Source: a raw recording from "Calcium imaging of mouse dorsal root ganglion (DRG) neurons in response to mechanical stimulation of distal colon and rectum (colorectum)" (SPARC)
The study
The authors remove mouse colorectum with its spinal nerves and attached dorsal root ganglia (DRGs), keep them alive in warm Krebs solution (32–34°C), stimulate the colorectum mechanically and then chemically, and image the ganglia to characterise and locate the afferent neurons.

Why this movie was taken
It is one of many recordings made to survey DRGs from T12 to S1. It shows the L2 DRG of a female mouse, 25.1 weeks, saline group. VGLUT2 sensory neurons express GCaMP6f (brighter when calcium rises); widefield. Only a small share of a ganglion's neurons serve the colon. The stimulus, read from the file name, is probably graded colorectal distension (15 to 60 mmHg steps); onset times are not recorded. Top panel: fluorescence as deposited, reduced in size. Bottom: the same field, aligned, showing each spot's rise over baseline relative to its surroundings (black none, white 4%), lightly smoothed; it hides field-wide changes, and movement, focus shifts or debris can light it up. Rings or crescents there when tissue shifts are probably dust. The 175 frames are one in 12 of 2100, so brief events can be missed. No time stamps (complete recordings in this series last about 30–35 s); scale not recorded.

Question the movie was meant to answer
Do any neurons in this ganglion change their calcium signal during the colorectal stimulus, and if so, which and when?

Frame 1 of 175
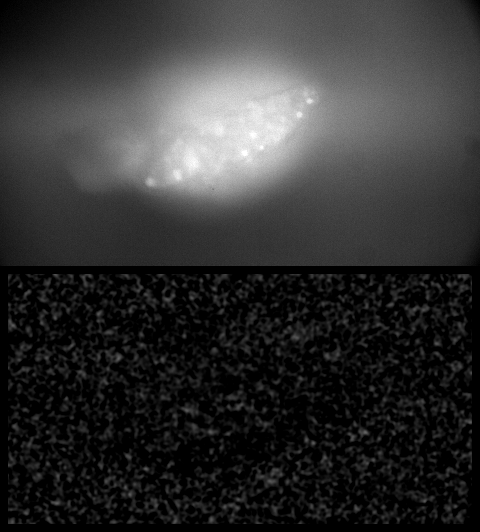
This L2 ganglion houses the cell bodies of sensory neurons whose axons split, one branch running to the periphery and the other to the spinal cord. From other work, colonic afferents reach the thoracolumbar ganglia through the lumbar splanchnic nerves, chiefly at T10–L1, and tracing found none at L3–L4 [PMC12401814]. L2 therefore sits at the edge of the colon's supply and may hold few of its neurons, or none. Stretching the gut wall depolarises colonic endings, and spikes travel centrally and can invade the soma, where voltage-gated calcium channels open and GCaMP6f brightens. Distension should pick out at most a few cells among many that serve skin, muscle and other viscera, with low-threshold cells joining at small pressures and high-threshold cells only at larger ones.

At this moment the ganglion appears to be at rest: the lower panel holds mostly fine, scattered noise across tissue and background alike, with no soma-sized rise. The VGLUT2 neurons form a packed, glowing mass, blurred by light from deeper cells, and fainter tissue at one end is probably the attached nerve or root. Several compact somata along one margin stand out, but their brightness need not mean firing; they may express more GCaMP6f, hold more resting calcium, or simply lie in focus. Only a rise over their own baseline would mark a response, and whether the colon is already being distended is unknown.

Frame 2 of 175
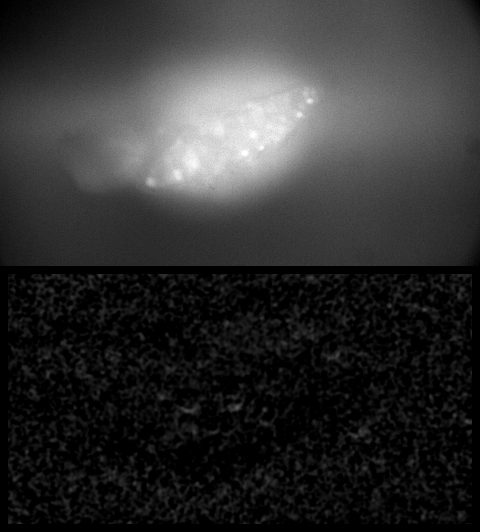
The ganglion's neurons stay at rest, with no soma filling in as it would if a train of spikes had opened its calcium channels. What stands out is a few faint, thin arcs among the packed cell bodies, already hinted at in the first frame and clearer now that the background is less noisy. A calcium rise should brighten a whole soma, because calcium entering at the membrane spreads through the cytoplasm, so slivers like these more likely mark cell edges or fixed dust. The ganglion has not moved measurably between these two frames, so the arcs suggest that it already lies slightly away from the position its baseline was taken from, rather than that it has just shifted.

If the recording lasts its usual 30–35 s, only about 0.2 s has passed. That is long enough for GCaMP6f to begin reporting a strong burst, but sparse spikes could go unseen in a widefield view. The quiet therefore does not show whether distension has started.

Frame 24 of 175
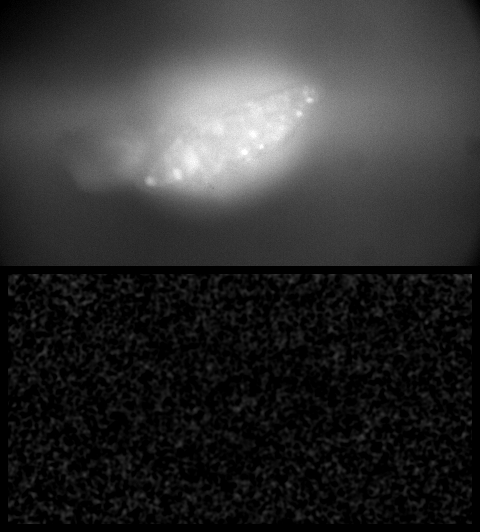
The neurons still show no calcium response: no soma fills in over its own baseline through about the first 4–5 s, if the recording lasts its usual length. The ganglion itself lies almost still for nearly all of that time. The same few thin arcs among the cell bodies kept their places, varied a little in strength, and have now faded together into the noise while the marginal somata sit very slightly displaced. Independent neurons would be unlikely to stop firing at once, and their calcium would fill whole somata. The shared loss therefore supports a small movement of the ganglion just beginning, perhaps from bath flow or a tug along the nerve, with the arcs being fixed dust that shows up when the tissue is off its baseline position.

The bright marginal somata stay about equally bright, so their glow looks like resting signal rather than a burst. If distension has begun, any colon-serving cells in view are below threshold, firing too sparsely, or too deep to register; otherwise the gut is simply not yet stretched.

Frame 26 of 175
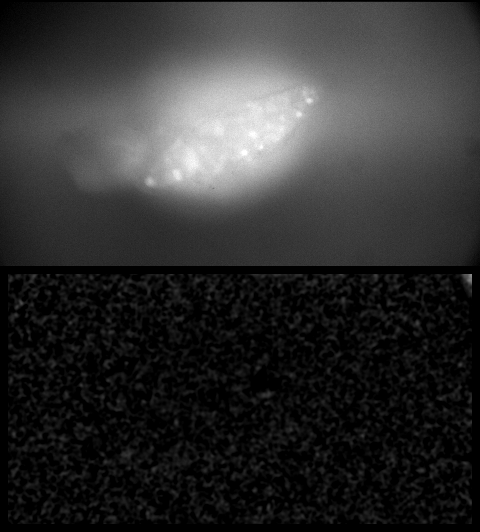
The ganglion has just been shifted abruptly, and its neurons show no calcium response in the roughly 0.4 s since the last note. Measured against fixed dust, the tissue jumps between the first two frames by about a quarter of the width of a small bright soma, then stays near the new position. Every soma takes part in the same displacement, whereas neurons that began firing would brighten in place, each on its own schedule. Slow settling would not start so suddenly after 4–5 s of stillness, so something outside the ganglion probably pulled or released it.

Among the packed cell bodies, a dark patch appears with a faint sliver beside it. That pairing fits an edge or fixed dust sliding relative to the tissue better than calcium entering a cell. The one clear rise, in the far corner outside the ganglion, has no neurons beneath it; it is probably the edge of the illuminated field shifting once the tissue is aligned.

A first step of gut stretch tugging through the nerves could do this, but a change in bath flow would look the same, so one jump does not date the distension.

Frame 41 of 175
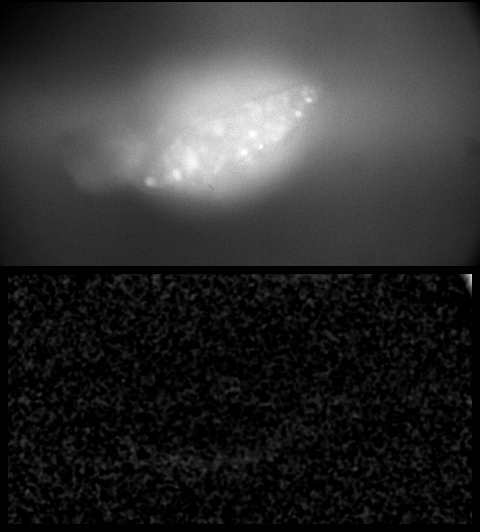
The ganglion's neurons still show no calcium response. Over roughly another 3 s, if the recording lasts its usual length, no soma rises as a unit over its baseline, and the bright marginal cells look as steady as before.

What does develop is a faint, broad band along the ganglion's blurred flank, just outside the row of marginal somata. It is clearest in the later part of the interval and still present now, though barely above the noise. A firing neuron, even a deep one, should give a rounded patch centred on its own body, whereas this band follows the contour of the whole ganglion. The ganglion is therefore probably tilting or sliding slightly, spreading its out-of-focus glow over that edge. Weak activity in several deep cells cannot be excluded, but would be unlikely to trace the margin so evenly.

If distension has begun, it has not yet recruited any detectable colonic afferent here.

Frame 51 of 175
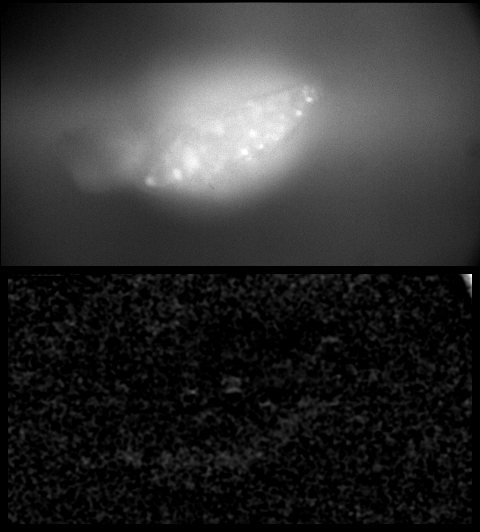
The ganglion's neurons still give no convincing calcium response over roughly another 2 s, if the recording lasts its usual length; the bright marginal somata keep their glow. One small patch among the packed cell bodies deserves watching. It began as a faint ring, became a crescent, and is now a pair of stacked bars about soma-sized. A firing neuron should fill in smoothly and keep its shape as GCaMP6f binds incoming calcium. This patch instead changes shape, while a second arc nearby comes and goes, so fixed dust beneath shifting tissue is the likelier source. A weak response in one cell cannot be ruled out.

The band along the ganglion's flank weakens, then returns and follows more of the margin. That wavering supports a tilt or slide of the whole ganglion, rather than deep cells firing together. Gut stretch could be pulling on it through the nerves, but nothing here shows that colonic afferents have been recruited.

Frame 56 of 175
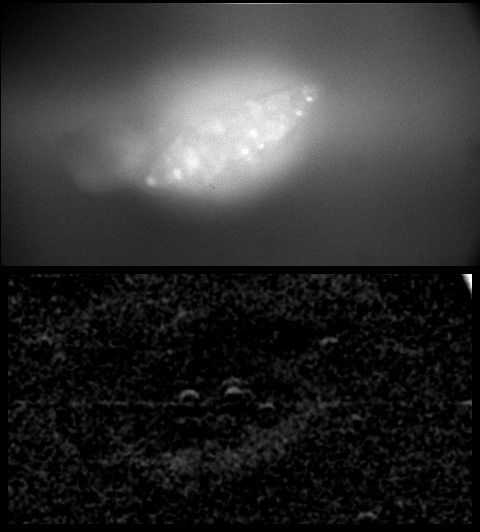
The ganglion is sliding steadily in one direction, and its neurons still show no calcium response over roughly another second, if the recording lasts its usual length. Arcs among the packed somata sharpen progressively and all bow the same way, and a matching one appears well outside the ganglion, where no cell bodies are visible. A thin straight line also crosses tissue and background alike, as a fixed camera pattern would once the moving tissue is aligned. Calcium entry would fill separate somata, so one shared displacement explains all of this better.

That largely settles the patch I left open last time: it is now a pair of stacked arcs like its neighbours, so dust is much likelier than a weakly active cell. The flank band strengthens along with the arcs, again fitting tilt or sliding. Colonic contraction or distension might be drawing on the nerves, but bath flow or slow settling would do the same. A small response beneath these arcs could be masked.

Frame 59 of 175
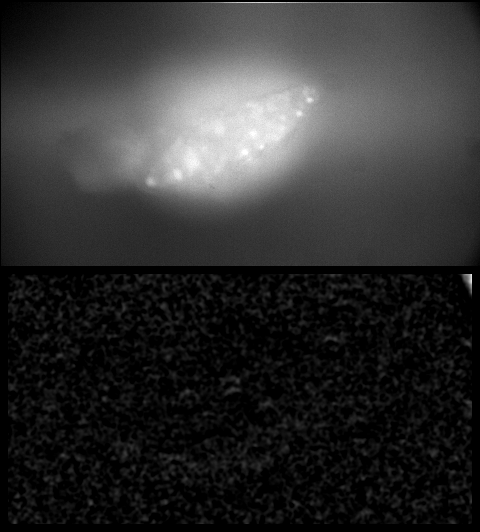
The ganglion is slipping back towards its earlier position, and its neurons still show no calcium response. The arcs and the flank band hold briefly, then fade together within about half a second, if the recording lasts its usual length, while the marginal somata shift slightly as a group. The arc outside the cell mass weakens with them, and the line crossing tissue and background disappears. Separate neurons clearing calcium would fade at their own rates, so a shared mechanical return explains this better.

My last note implied a one-way slide; this looks more like a reversible excursion, which makes slow settling less likely. A passing tug through the nerves, perhaps from the colon, or a change in bath flow could do it, with the tissue probably recoiling elastically.

As the arcs fade, they uncover no filled soma. A sustained response hidden beneath them is therefore unlikely, though a brief or weak one could have been missed.

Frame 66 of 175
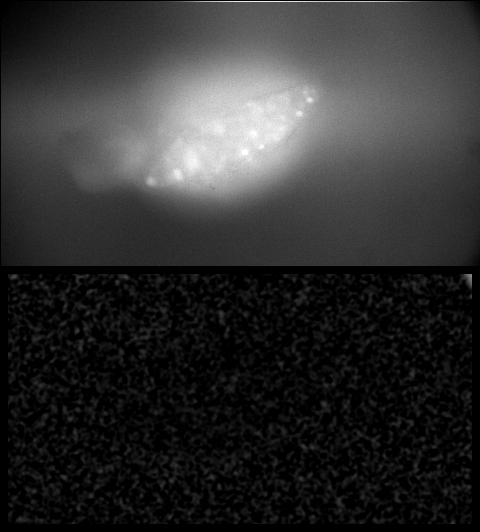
The ganglion has settled midway between the place it held before its first jump and the far end of the excursion, and its neurons remain at rest. The last arcs among the packed somata dissolve into the noise within about 0.4 s, if the recording lasts its usual length, and for roughly the next second no soma rises over its baseline. The marginal cells keep a steady glow.

This quiet also narrows what the movement could have hidden. In earlier work on the same kind of preparation, GCaMP6f in sensory somata usually took 1–2 s to return to baseline [PMC6513768], so a sizeable burst late in the excursion should have left a fading, filled cell body. None is visible, although a few spikes or a deep cell could still escape detection. If the tug came from the colon, it recruited no detectable afferent here.

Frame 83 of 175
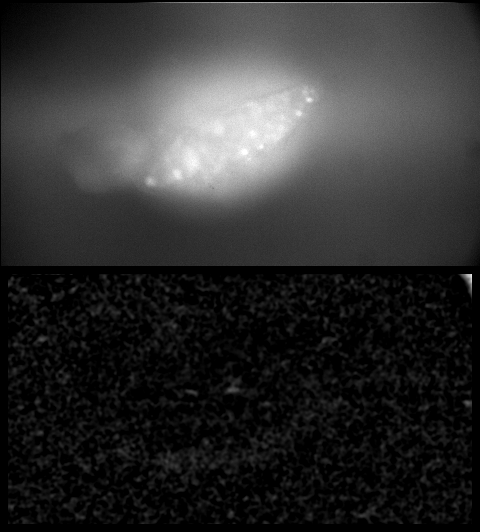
The ganglion lies still for about 3 s, if the recording lasts its usual length, and near the end of that rest one small neuron may have fired briefly. A round spot about as wide as the small bright somata appears among the packed cells near the margin opposite the bright row. It rises by about 1% between one frame and the next, around frame 80, then fades over roughly half a second. That is the quick rise and slower fall expected of a few spikes, and it begins before the tissue shifts, with a filled shape unlike the arcs. It is the strongest brief event of its kind here, but it is small and single, so drifting debris or chance remains possible. Single spikes gave over 3% in earlier work [PMC6513768], though out-of-focus glow would dilute that.

The ganglion then jumps within about 0.2–0.4 s in the direction of the first excursion. Thin slivers reappear among the somata, the flank band returns and small streaks light up well outside the cell mass, so tissue and empty background change together. The return of the same pattern after a still spell favours a repeated, sudden tug over slow settling; two or three episodes are too few to show a rhythm. A weak response beneath the slivers could be masked.

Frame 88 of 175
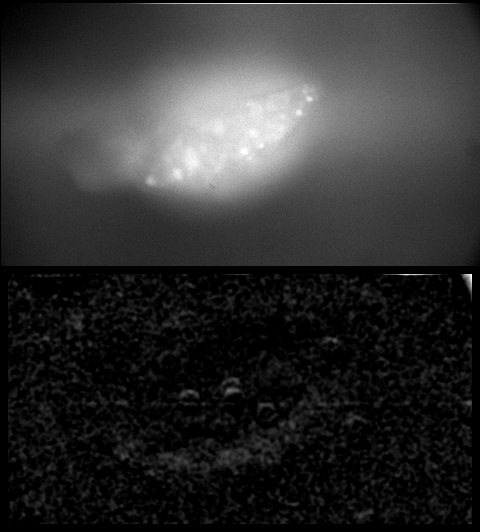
The ganglion is held near the far end of its second clear excursion, and its neurons show no calcium response. Most of the displacement came in the jump just before; over roughly the next 0.9 s, if the recording lasts its usual length, the tissue creeps only a little further. The slivers among the packed somata sharpen into arcs that all bow the same way, matching arcs appear outside the cell mass, the flank band strengthens and the line crossing tissue and background returns. No soma fills in, and the bright marginal cells keep their glow. The spot that brightened before the jump has faded.

The arcs have the same form and places as in the earlier excursion, so the tissue is probably moving along the same path over the same fixed dust. A repeatable path suggests a tether, such as the nerve, pulling or slackening in one direction. This excised preparation has no heartbeat or breathing, which leaves colonic contraction, a change in distension or pulsed bath flow as likely drivers. If the gut is responsible, its stretch is not detectably exciting neurons here, though weak responses may be masked.

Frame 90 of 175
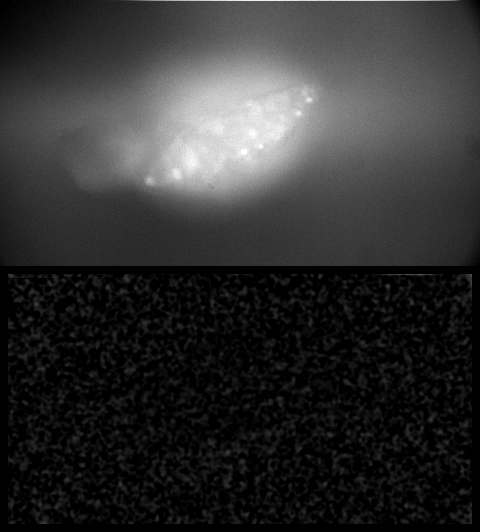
The ganglion is thrown back within about 0.2 s, if the recording lasts its usual length, and its neurons again show no calcium response. It does not stop at the position it held before this excursion but comes to lie slightly beyond it, a swing of nearly half the width of a small soma. The arcs, the flank band and the line across tissue and background vanish together. A strong calcium rise in DRG somata would not normally clear so abruptly, or from every place at once, so this confirms movement.

This excursion began as sharply as it ended, with about 1.2 s held in between. Smooth muscle usually contracts and relaxes slowly, so square-edged shifts argue against colonic contraction; earlier work with this kind of preparation also kept nifedipine in the bath [PMC6513768]. Something switched on and off fits better, such as valves changing the pressure in the gut or pulsed bath flow. The return comes about 5.5–6.5 s after the previous one, but two returns do not make a rhythm.

No lingering filled soma is uncovered, so a sizeable burst during this excursion is unlikely; weak or deep activity could still be missed.

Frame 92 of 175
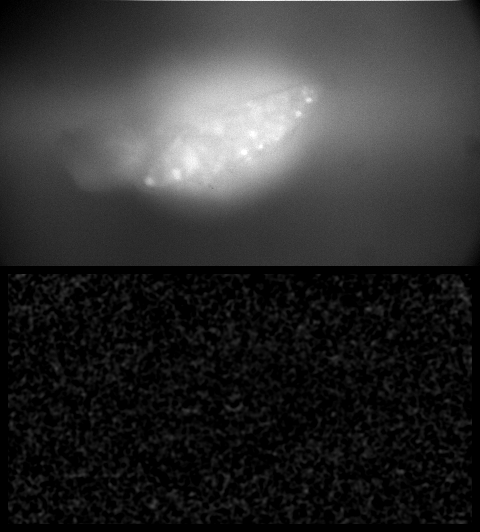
The ganglion stays where the release left it, slightly beyond its earlier resting position, and its neurons still show no calcium response. Over about 0.4 s, if the recording lasts its usual length, a thin arc and a fainter bar appear among the packed somata, barely above the noise. They sit on the opposite side of the same fixed dust marks and bow the opposite way from those of the two excursions, as expected if the tissue now lies on the other side of its baseline position. A firing neuron would instead brighten as a whole soma and keep rising or hold its level as calcium accumulated.

After the first excursion the tissue came back to its baseline position; this time it overshoots and holds. A simple elastic recoil would be expected to swing back, so a steady force, perhaps a different level of tension along the nerve, is more likely. That could be a new step of gut distension, but neither the step nor any afferent recruitment can be established from this alone.

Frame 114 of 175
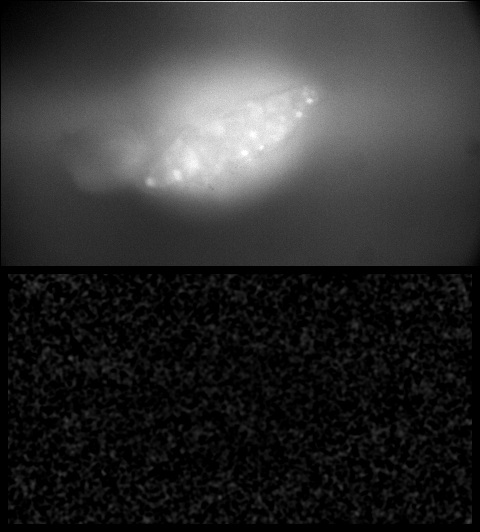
The ganglion is held at its offset for about 4–5 s, if the recording lasts its usual length, and its neurons stay at rest. From the release near frame 90 it lies steadily to one side, with faint arcs bowing the same way throughout, and only in the last frame or two does it start to let go. A held, flat displacement of this kind is what a sustained tension would give, rather than the dying swing of a rebound.

This is among the more informative stretches, because little movement is present to mask a cell. A sustained train in a shallow colonic afferent should have accumulated enough calcium to fill its soma within this time, and none did. The marginal somata vary by well under 1%. One speck brightens for about half a second near frame 98, but it lies beside the dark patch seen after the first jump and comes with a small sideways shift of the frame, so a fixed mark is likelier than a neuron. If the gut is being held distended here, it is not strongly driving visible neurons. Sparse firing, brief events or deep cells could still escape detection.

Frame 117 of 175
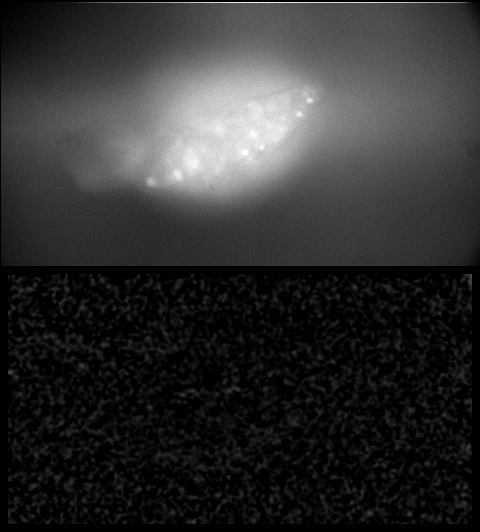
The ganglion's neurons stay at rest, but the tissue has let go of its offset and crossed to the other side of its baseline position. Over roughly the last half-second, if the recording lasts its usual length, a few short, flat streaks emerge together among the packed somata, on the side of the dust marks where the arcs of the two excursions lay. They sit barely above the noise, next to a patch that darkens, and the far corner with no cell bodies beneath it also lights up a little. Calcium entering a firing neuron would fill one rounded soma; several parallel slivers paired with a dark patch fit fixed dust under moving tissue better. The bright marginal somata keep their glow.

The total shift is about a quarter of a small soma's width, comparable to the earlier jumps though less abrupt. It therefore looks like the start of another excursion, even though the flank band is not yet evident. It follows a hold of about 24 frames, close to the length of the still stretch that preceded the second excursion. Nothing here shows that colonic afferents have been recruited.

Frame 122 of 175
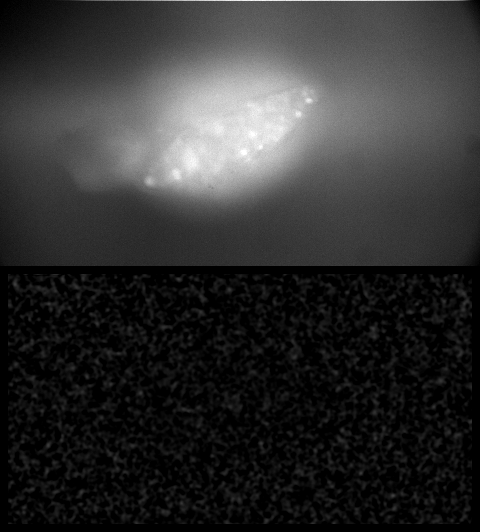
The ganglion has completed a third short excursion and been thrown back, and its neurons still show no calcium response. Over roughly 0.6 s, if the recording lasts its usual length, the slivers grow into the familiar bowed arcs and the flank band returns. The tissue then swings past its baseline position between two sampled frames, and everything fades without uncovering a filled soma.

The returns near frames 58, 90 and 122 are 32 frames apart, about 5.5–6.5 s. Each cycle has a long still stretch of about 24 frames and a short excursion of about 8. In an earlier study with this kind of preparation, valves stepped the colorectum through 15, 30, 45 and 60 mmHg for 5 s each [PMC6513768]. An L5 recording of this series named as distension shows the same timing, its ganglion being shifted for four stretches of about 24 frames with about 8 between. The long stretches are therefore probably the gut held distended, and the short excursions the intervals between pressures; pulsed bath flow now fits less well. If so, the nerve is carrying gut stretch to the ganglion mechanically, while no visible neuron reports it by a sustained calcium rise. Weak or deep activity could be missed.

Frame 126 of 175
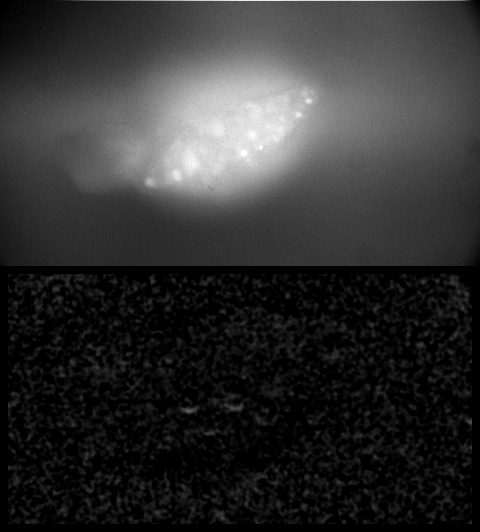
The ganglion is being held on the far side of its baseline position after its third return, and its neurons still show no calcium response. The return itself carried it there, further than after the release near frame 90, and over roughly 0.7 s, if the recording lasts its usual length, it changes little more. Two short arcs appear together among the packed somata and strengthen, joined by a fainter sliver; they bow the opposite way from those of the excursions, as expected from tissue on the other side of the same dust. Whole somata would fill if afferents were firing. The marginal somata do not gain signal.

The place where the ganglion comes to rest has moved further in the same direction after each of the three returns. A rebound or settling fluid would give no such progression, whereas rising gut pressure pulling harder on the nerve would. This probably marks the start of another distension step, higher than the last, when high-threshold afferents would be most likely to join. None is visible so far, and weak activity under the arcs could be masked.

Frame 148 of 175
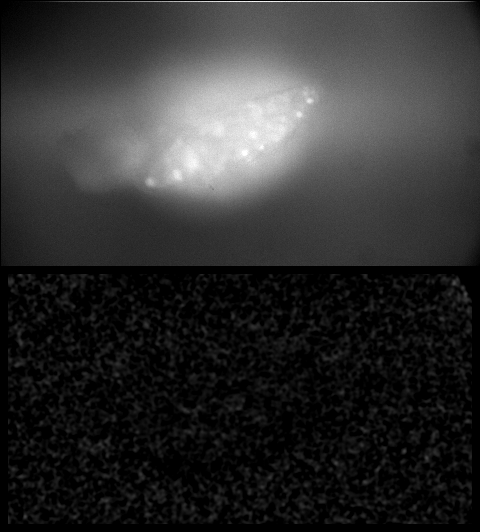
The ganglion is held on the far side for most of this interval, then begins to let go, and its neurons show no calcium response. From the return near frame 122 the hold lasts about 25 frames, or 4–5 s if the recording lasts its usual length, close to the two still stretches before it. The arcs among the packed somata persist at similar strength throughout, bowing the opposite way from those of the short excursions, then almost vanish within about 0.8 s as the tissue slips back.

A sustained signal is what a slowly adapting afferent might give during a held distension, but these arcs follow dust marks and never fill a soma. A patch on the blurred flank, beyond the marginal cells, is clear at only one moment and gone about 0.6 s later, so tilt is likelier.

The flat hold, with the largest offset of the three, fits a last and highest distension step better than elastic rebound, which should have died away. If so, the strongest stretch of the gut left the visible somata at rest: a soma-sized rise of about 1% repeated at these steps should have been detectable, while isolated weak or deep responses could still be missed.

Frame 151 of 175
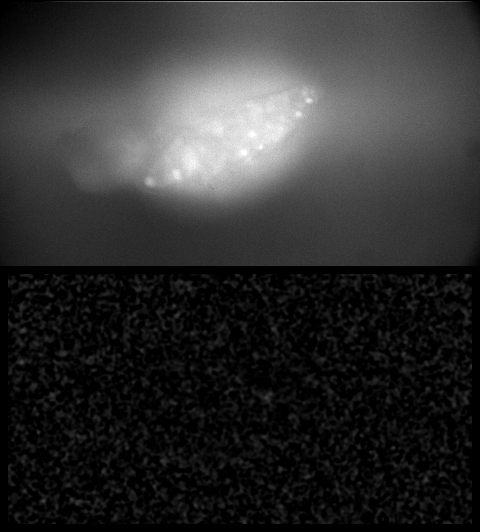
The ganglion finishes returning from its held offset to about its baseline position, and its neurons show no convincing calcium response over roughly 0.5 s, if the recording lasts its usual length. The last slivers among the packed somata sink into the noise, and the glow in the far corner, where there are no neurons, disappears. The marginal somata shift slightly together without gaining signal.

This return runs in the opposite direction to those near frames 58, 90 and 122 and takes the better part of a second, where they took a few tenths. It is therefore the end of the long hold rather than a weaker version of the same release, and fits pressure being let off the gut. The hold was about as long as the ones before it.

A faint speck lies among the cells near the marginal row, beside a dark patch. It sits where a similar pair appeared after the first jump and again near frame 98, each time as the frame shifted, so a fixed mark is likelier than a firing afferent, which should fill a soma and persist. No held response emerges as the arcs clear.

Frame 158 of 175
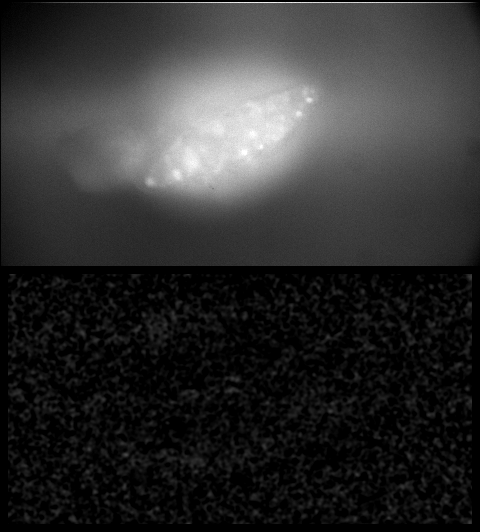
The ganglion rests for roughly 0.8 s, if the recording lasts its usual length, then probably begins to slide again, and its neurons show no convincing calcium response. Over the last half-second faint slivers return among the packed somata and a weak trace of the flank band reappears, while the marginal cells keep their glow.

A new feature is a dim, rounded haze that emerges with them on the blurred flank opposite the marginal row, and it holds through the last three frames. A deep, out-of-focus neuron could look like this as its calcium rose, so it deserves watching. It is barely above the noise, though, lies beyond the sharply focused cells and arrives with the slivers, so a tilt redistributing the ganglion's glow is likelier. A cell's signal should outlast the next release; a tilt should vanish with it.

The speck near the marginal row has faded, so it gives no sign of sustained firing.

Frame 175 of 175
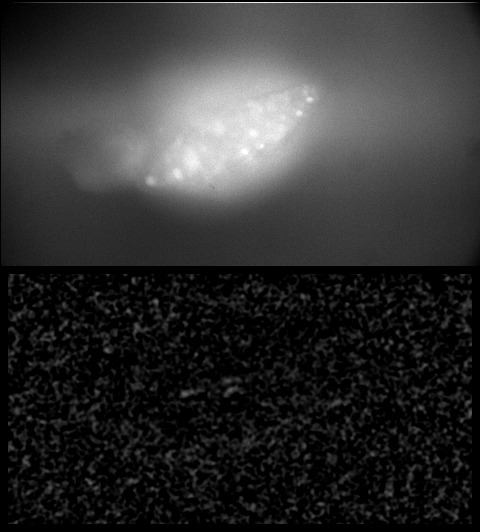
The ganglion creeps slowly a little further to one side until the recording ends, and its neurons show no convincing calcium response over this last 3 s or so, if it lasts its usual length. The dim haze I was watching on the blurred flank thins within about a second while the slivers among the packed somata persist. It therefore did not wait for a release as I proposed; a passing tilt or chance is likelier than a strongly firing deep neuron, whose calcium should have lasted longer.

A weak flank band persists, then is lost in the last frame, where two flat bars stand out. Noise rises everywhere in that frame, so their apparent gain is not calcium entry. No abrupt jump occurs, although another hold would have been due within about 1.5 s of the last one ending if the cycle had continued. The silence fits a pressure series that was over, with the tissue relaxing slowly, and counts against a bath pulsing regularly.

Across the sampled frames, no neuron responds repeatedly enough to be called a colonic afferent; the brief spot near frame 80 is the only candidate for firing. Distension may have missed this ganglion's visible cells, or evoked only sparse, brief or deep firing.

